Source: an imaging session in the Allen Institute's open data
# A pause in the images releases VIP interneurons in V1 and LM, but not in area AL

When an expected picture fails to appear, VIP interneurons in mouse visual cortex become strongly active. This is often read as a surprise signal, and VIP cells are often treated as carrying one message across the cortex. In the mouse described here, VIP cells were watched in four visual areas at once, and neither idea is enough.

Nearly every VIP cell in primary visual cortex (V1) and the lateromedial area (LM) answered a missing picture. Those in the neighbouring anterolateral area (AL) stirred only slightly, when the picture came back. When the pictures ended altogether, the V1 and LM cells stayed active for five minutes, long after any surprise should have passed. The simplest account is that running drives VIP cells in all the areas, while pictures hold them down mainly in V1 and LM. A missing picture briefly lifts that restraint, probably with some rebound.

## The cells and the experiment

VIP cells, named for the vasoactive intestinal peptide they make, are inhibitory neurons that mainly inhibit other inhibitory neurons. Their chief targets are somatostatin cells, which inhibit the dendrites of pyramidal cells and also inhibit VIP cells in return. Active VIP cells are therefore thought to make the local circuit more responsive. Earlier work showed that in V1 they are active during locomotion, favour faint stimuli and are suppressed by high contrast (Millman et al., 2020, eLife).

Two-photon imaging of the calcium indicator GCaMP6f followed 73 VIP cells in a seven-month-old male mouse, 160 to 310 µm below the surface, about 11 times a second. There were 39 in V1, 10 in LM, 16 in AL and 8 in the anteromedial area (AM). Activity is given as the percentage by which a cell's fluorescence exceeds its own baseline (ΔF/F), and differences are given in percentage points.

For an hour, a natural image flashed for 250 ms every 750 ms, with grey in between. The mouse earned water by licking when the image changed to another in a set of eight. On 180 occasions a flash was omitted. Five minutes of grey screen came before and after the task, and a repeated short film closed the session. This was the animal's third session with this image set. It ran for 89% of the task, typically at 17 cm/s, and cut short 58% of trials by licking early. It licked in time for 39% of the test changes and 6% of sham changes, and its success fell below 20% in the last ten minutes.

## A missing image divides the areas

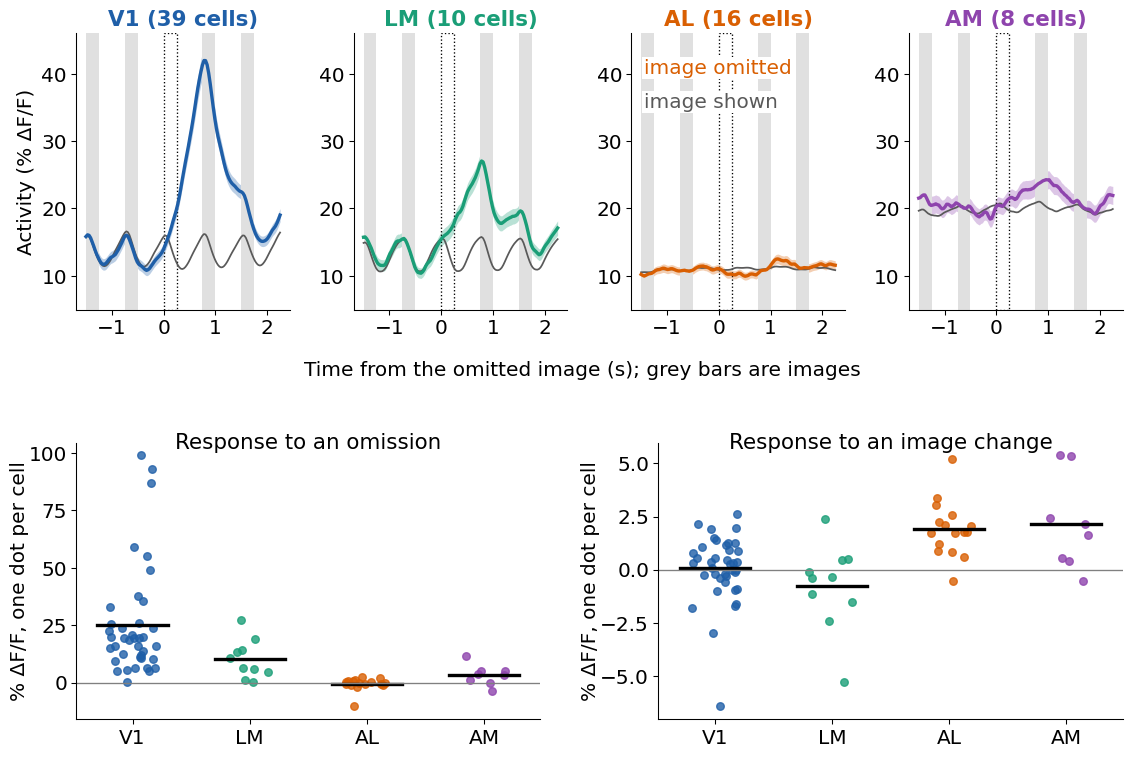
*Top: mean activity around omitted and ordinary flashes. Bottom: each cell's response to an omission and to an image change, with area means in black. The two lower scales differ greatly.*

In V1 and LM, each image turned VIP cells down. Their fluorescence reached its lowest point about 350 ms after image onset, then climbed by about 4 points through the grey gap until the next image cut it off. This ramp was present in 47 of the 49 cells. Only one or two were clearly excited during any of the eight images.

Garrett et al. (2020, eLife) found that novel images excite VIP cells, whereas familiar ones produce this pattern of suppression and ramping. These cells were thus already in the familiar mode by their third session with the set.

When a flash was omitted, the climb continued and steepened until the next image arrived. Activity rose by 25 points in V1, where 38 of 39 cells responded, and by 10 points in LM, where 9 of 10 did. AM gave a small response of 3 points, in 5 of 8 cells. In AL the change was −0.5 points, with a standard error of 0.4, and only 1 of 16 cells rose. The AL population had no net ramp in ordinary gaps either.

Depth does not explain the difference. The upper V1 cells responded more than the lower ones (30 against 17 points), but the lower ones lay at 250 µm, where AL cells gave −1. The contrast also held among the brightest cells alone, and the signal from tissue surrounding the V1 cells was only about a sixth the size of their own. Nor were the AL cells blind. Twelve of the 16 changed their mean activity with the image being shown, and half followed the film reliably after allowing for running and pupil size.

One possible mechanism is that images recruit strong somatostatin inhibition of VIP cells in V1 and LM, and less in AL. That is a guess, since no somatostatin cells were recorded. The AL field may also have viewed a less effective part of the screen.

## A changed image pushes the areas in opposite directions

When the image changed, AL cells rose by 1.9 points within half a second, with 15 of 16 moving upward, although only a few did so convincingly on their own. AM cells rose by 2.2 points, and V1 and LM cells did not rise. The AL response was similar whether the mouse caught or missed the change (1.8 and 2.1 points), and at most 0.5 points when it licked by mistake, so it does not reflect licking. Nor is it specific to a change: the same image returning after an omission raised AL by 1.8 points, again in 15 of 16 cells.

In V1 and LM, a new image instead weakened the ramp that followed it. After missed changes, the ramp fell from about 5 points to less than 1 in both areas. It had largely recovered one flash later.

Over a third of these misses were really late licks, for which the mouse braked. On 49 missed changes with steady running, the LM ramp still vanished (0.2 points against 5.1 after repeats). The V1 ramp fell only to 3.1, and the AL rise was at the edge of detection. The LM effect thus appears to be visual, while about half of the V1 effect went with movement.

One possible explanation is that a new image, or one returning after a pause, drives pyramidal cells that are less adapted. Their stronger volley could deepen the inhibition of VIP cells in LM, while mildly exciting them in AL.

## The release lasts for minutes after the task

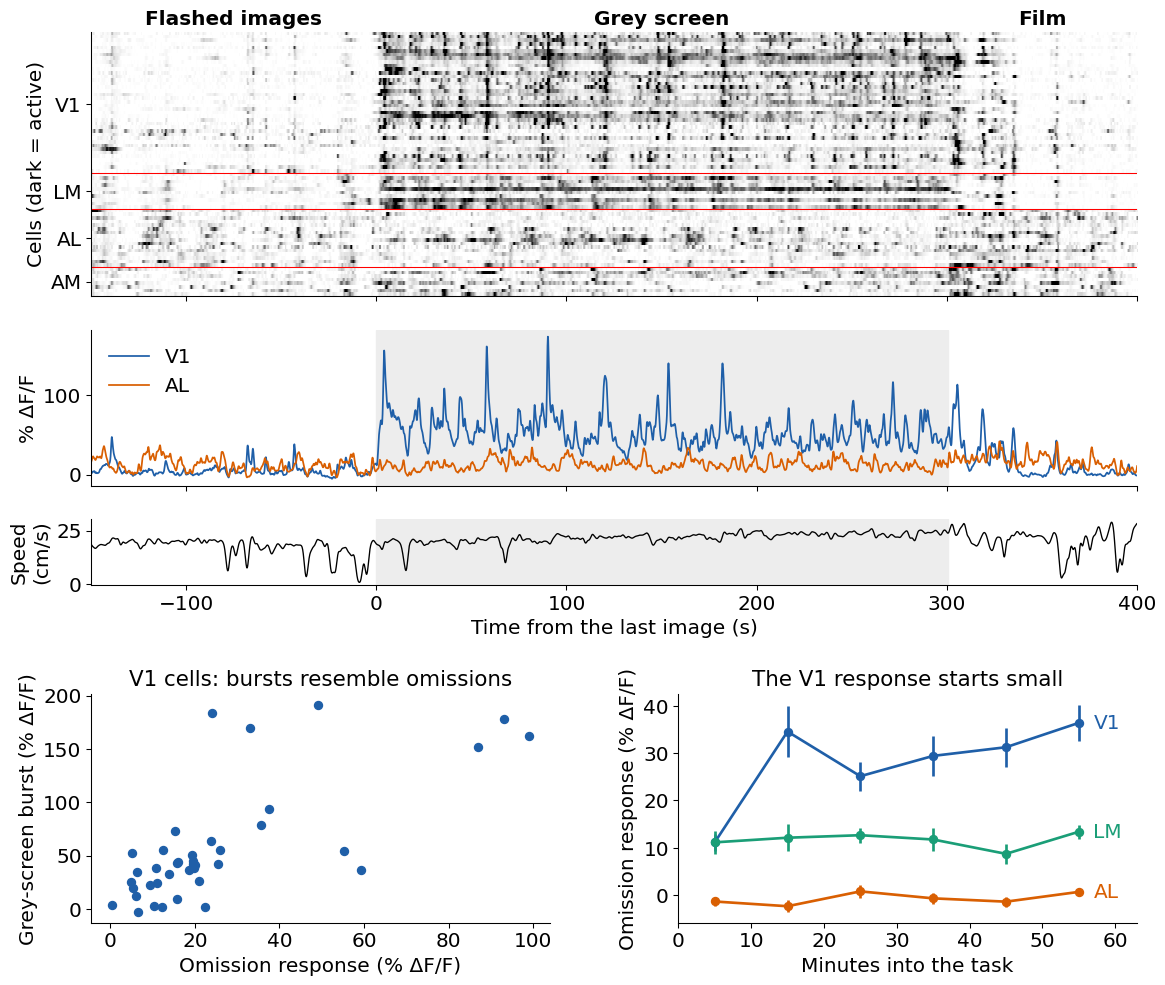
*Top: all cells, the V1 and AL averages, and running speed as the task gives way to grey screen and then to the film. Bottom left: each V1 cell's rise in grey-screen bursts against its omission response. Bottom right: omission responses during running, over the hour.*

The end of the task amounted to an omission that went on for five minutes. V1 activity climbed as it did in any omission, and then stayed up. At matched running speeds, it averaged 14% in the last ten minutes of the task and 55% on the grey screen, above the 42% peak of an average omission. LM went from 11% to 48%. Both subsided only slowly, V1 from 67% in the first minute to 52% in the fifth and LM from 60% to 44%.

The areas were ordered as they had been for omissions. AM rose modestly, from 17% to 25%, and AL barely moved, from 11% to 13%. Thirty-nine of the 49 V1 and LM cells were more active on the grey screen than in any five minutes of the task. Within V1, cells with larger omission responses had larger sustained rises (rank correlation 0.62).

Comparing moments of similar pupil size left the V1 difference intact, at 13% against 55%. A slow drift in the recording cannot explain it either: the rise took seconds, and during the film V1 and LM fell back to 16% and 11%.

These cells therefore need no freshly violated prediction to be highly active. The omission response looks like the first second of an escape from visual suppression. This agrees with electrical recordings in the same task, in which visual cortical firing ramps smoothly through the moment of the missing image (Nitzan and Buzsáki, 2025, Science Advances).

Blankness alone, however, did much less. On the grey screen before the task, at the same running speed, V1 reached only 26%, against 17% in the first ten minutes of images. LM, at 17%, was no more active than during those images. Most of the later activity therefore depended on something that changed over the hour. Stimulation may have left a slowly fading rebound, or the animal may have been more aroused, as its pupil was about a quarter wider.

## V1 cells burst together on the blank screen

On the grey screen after the task, the V1 population produced 23 large bursts among many smaller ones, one every 13 seconds on average. Each lasted about a second and added some 57 points to the already high level. Thirty-four of the 39 cells took part, though six supplied nearly half the signal. The bursts were local. LM rose by only 10 points at those moments, and AL hardly at all. Bursts of this size were all but absent before the task.

They were not wholly independent of behaviour. Running quickened by about 1 cm/s at a burst, and the eye had jumped in the three seconds before 58% of bursts, against 36% of other moments.

The bursts recruited cells in much the same proportions as omissions did. A cell's share in the bursts correlated at 0.69 with its omission response, or 0.63 after allowing for how much each cell fluctuated in general. It was unrelated to the size of the cell's ordinary ramp (0.02). During the task, 56 of 87 comparable bursts followed an omission within 1.5 seconds.

Smaller fluctuations were also organised by area. With the effects of images, running, licking, pupil and brain motion set aside, pairs of cells correlated at 0.23 within V1, 0.25 within LM and 0.14 within AL. Pairs spanning V1 and LM correlated at 0.13, and pairs spanning V1 and AL at just 0.03. V1 cells more than half the field of view apart still correlated at 0.21, so this was not light spilling between neighbours. The V1 pairs most closely coupled in the task tended to be so on the grey screen too (correlation 0.58).

V1 thus seems to contain a group of VIP cells that tends to fire together when a run of images stops. Mutual inhibition with somatostatin cells could amplify a small push into such a burst, because any VIP activity would weaken its own brake. A shared local excitatory input would fit equally well.

## The V1 omission response starts small

In the first ten minutes of the task, omissions during running raised V1 activity by 11 points, no more than in LM. Over the remaining fifty minutes they raised it by 31 points, and 37 of the 39 cells increased their response. LM stayed where it was, at 11 and then 12 points.

The step had already happened by the second ten minutes, when the mouse ran no faster and its pupil was no wider. Mean V1 activity hardly changed. Across the whole hour, however, the upward trend could not be separated from a gradual widening of the pupil. The response stayed large at the end, when the mouse was missing most changes, so it does not depend on good performance.

The animal had met omissions in six earlier sessions, so it was not learning that they occur. Nitzan and Buzsáki also report omission activity growing within a session. One guess is that repeated flashing gradually tires the inhibition onto V1 VIP cells, letting them escape faster. This would fit the stronger grey-screen activity after the task. It would not explain LM, whose grey-screen activity grew while its omission response did not.

## The gaps between images carry the image's identity

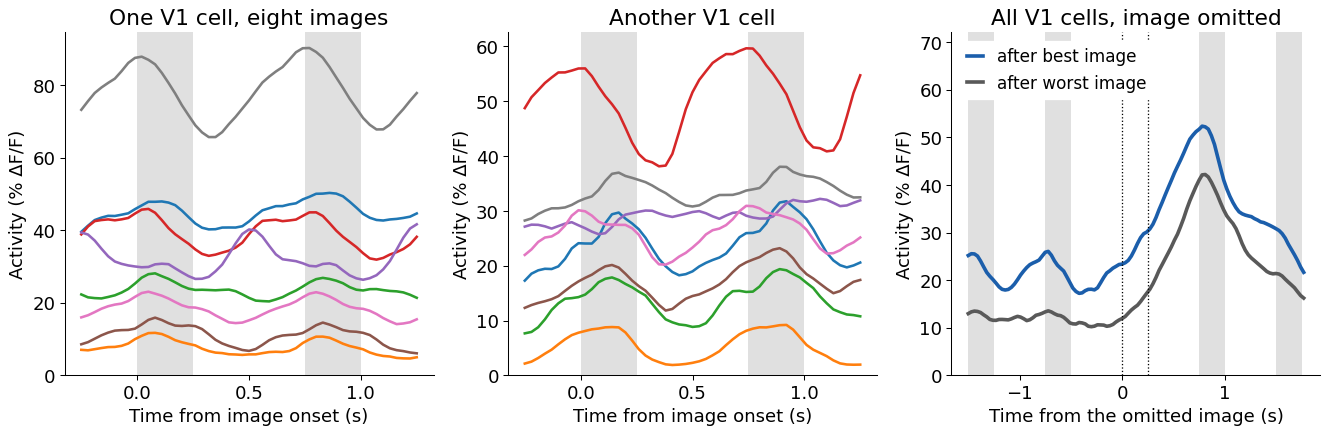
*Left and middle: two selective V1 cells, with one line for each image and grey bars marking the flashes. Right: the V1 average when each cell's best or worst image is omitted (dotted lines). Images were ranked by the ramp on separate trials.*

Although images suppressed these cells, the cells were far from indifferent to which image it was. The ramp depended on the image in 29 of 39 V1 cells and 9 of 10 LM cells. In V1 it averaged 7.3 points after a cell's best image and 1.9 after its worst, measured on trials not used to rank them. Different cells preferred different images.

Activity in the last quarter second of a single grey gap identified the image 52% of the time from the V1 cells and 71% of the time from all 73, where chance is 12.5%. Running, pupil, eye position and brain motion together managed 15%. Part of this information is calcium lingering from earlier flashes, but the V1 rise within the gap still gave 26% by itself.

An omission neither amplified this preference nor erased it. V1 cells rose by a further 27 points or so after both their best and their worst image, so the best kept a lead of about 11 points. Yet the pattern of this further rise across cells still identified the image about 25% of the time, as well as the ordinary ramp did, though with different preferences. This departs from reports that VIP omission responses are unspecific (Najafi et al., 2025, iScience).

Gap activity may therefore have two stages. The first is sharply selective, and could be a rebound from inhibition or input from nearby pyramidal cells responding to the image's disappearance. The second recruits nearly the whole population after any image, in proportions that the image still shapes. Because the images repeat, this could be an aftereffect of the last image as easily as an expectation of the next.

## Rest and drinking quieten all four areas

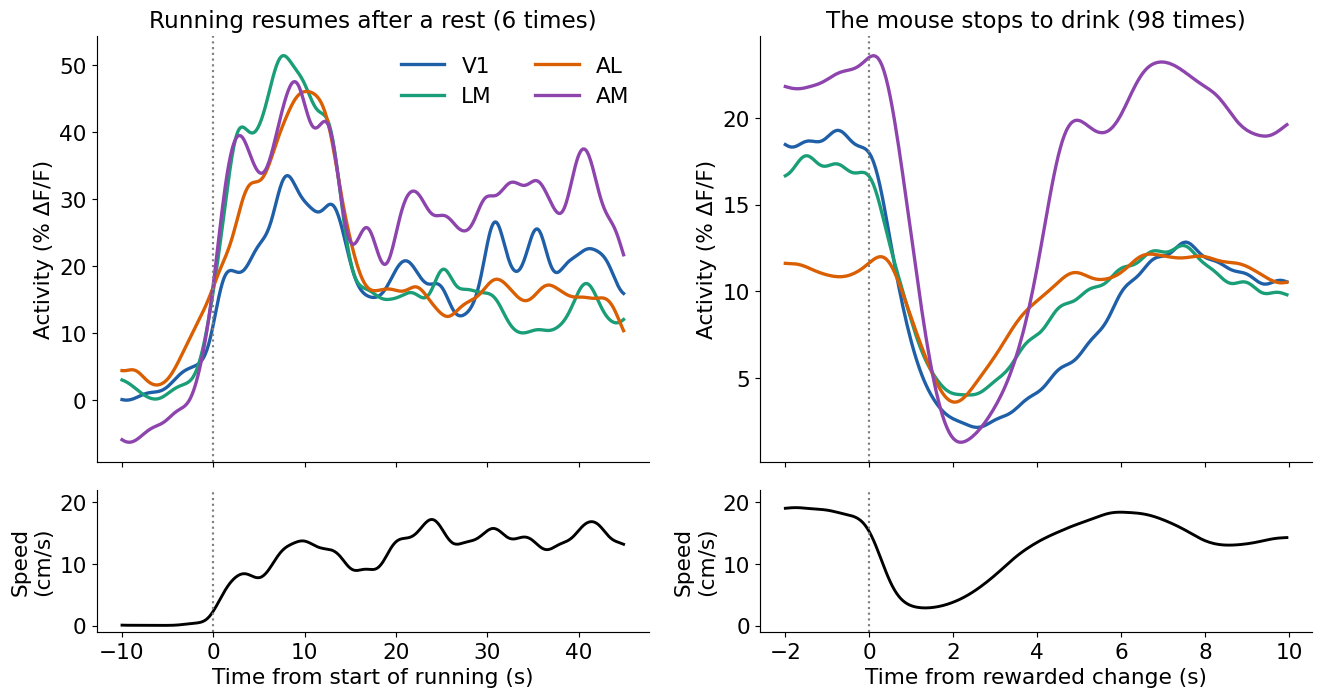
*Mean activity in each area, with running speed beneath, when the mouse resumes running after a long rest (left) and when it stops for water (right).*

What the four areas shared was a dependence on the animal's state. In the few long rests during the task, mean activity fell from between 12% and 22% to 5% or less in every area. The V1 ramp disappeared, falling from 4.8 points during running to 0.2. The 14 omissions that found the mouse still raised V1 by 10 points, against 28 during running, and LM by 1 against 12. Removing the image achieves much less when there is little drive to uncover.

The return to running produced an overshoot. In the first ten seconds, AL reached 33% and LM 42%. Half a minute later they had settled to 14% and 13%, although the mouse was by then running faster. V1 overshot after only three of the session's six long rests, but AL did after all six, which also shows that its cells could produce large signals. The drive seems to follow the transition into arousal more than speed itself. A widespread modulator such as acetylcholine is a plausible source.

Reward brought no visible excitation. As the mouse stopped to drink, 68 of the 73 cells became less active, with V1 falling from 19% to under 3%. No cell showed a reliable rise just after the water arrived. AL and AM had recovered halfway 3 to 4 seconds after the image change, in step with running. V1 and LM took about 6 seconds, though that estimate is much less certain.

This contrasts with the cortex-wide excitation of VIP cells by reward during early learning of an auditory task (Szadai et al., 2022, eLife). Here the reward was long familiar and interrupted almost constant running. Unrewarded stops also lowered activity, though by less, so the loss of running drive could have hidden a small reward signal.

## What this suggests about the circuit

In this mouse, VIP activity depended on a drive related to running and arousal, shared by all four areas, and on a visual restraint that differed sharply between them. If VIP cells relieve pyramidal cells of inhibition, as other work indicates, V1 and LM would become most responsive when a moving animal's view empties after strong stimulation. That would suit the detection of faint things. AL would follow the animal's state with much less regard to whether the screen was empty.

This is one session, with one patch of each area and only 8 to 16 cells in each higher area. The imaging was also less clear in AL and AM. The differences between these patches are large, but whether they belong to the areas themselves, to the part of the visual field sampled or to different subtypes of VIP cell needs other animals to settle.

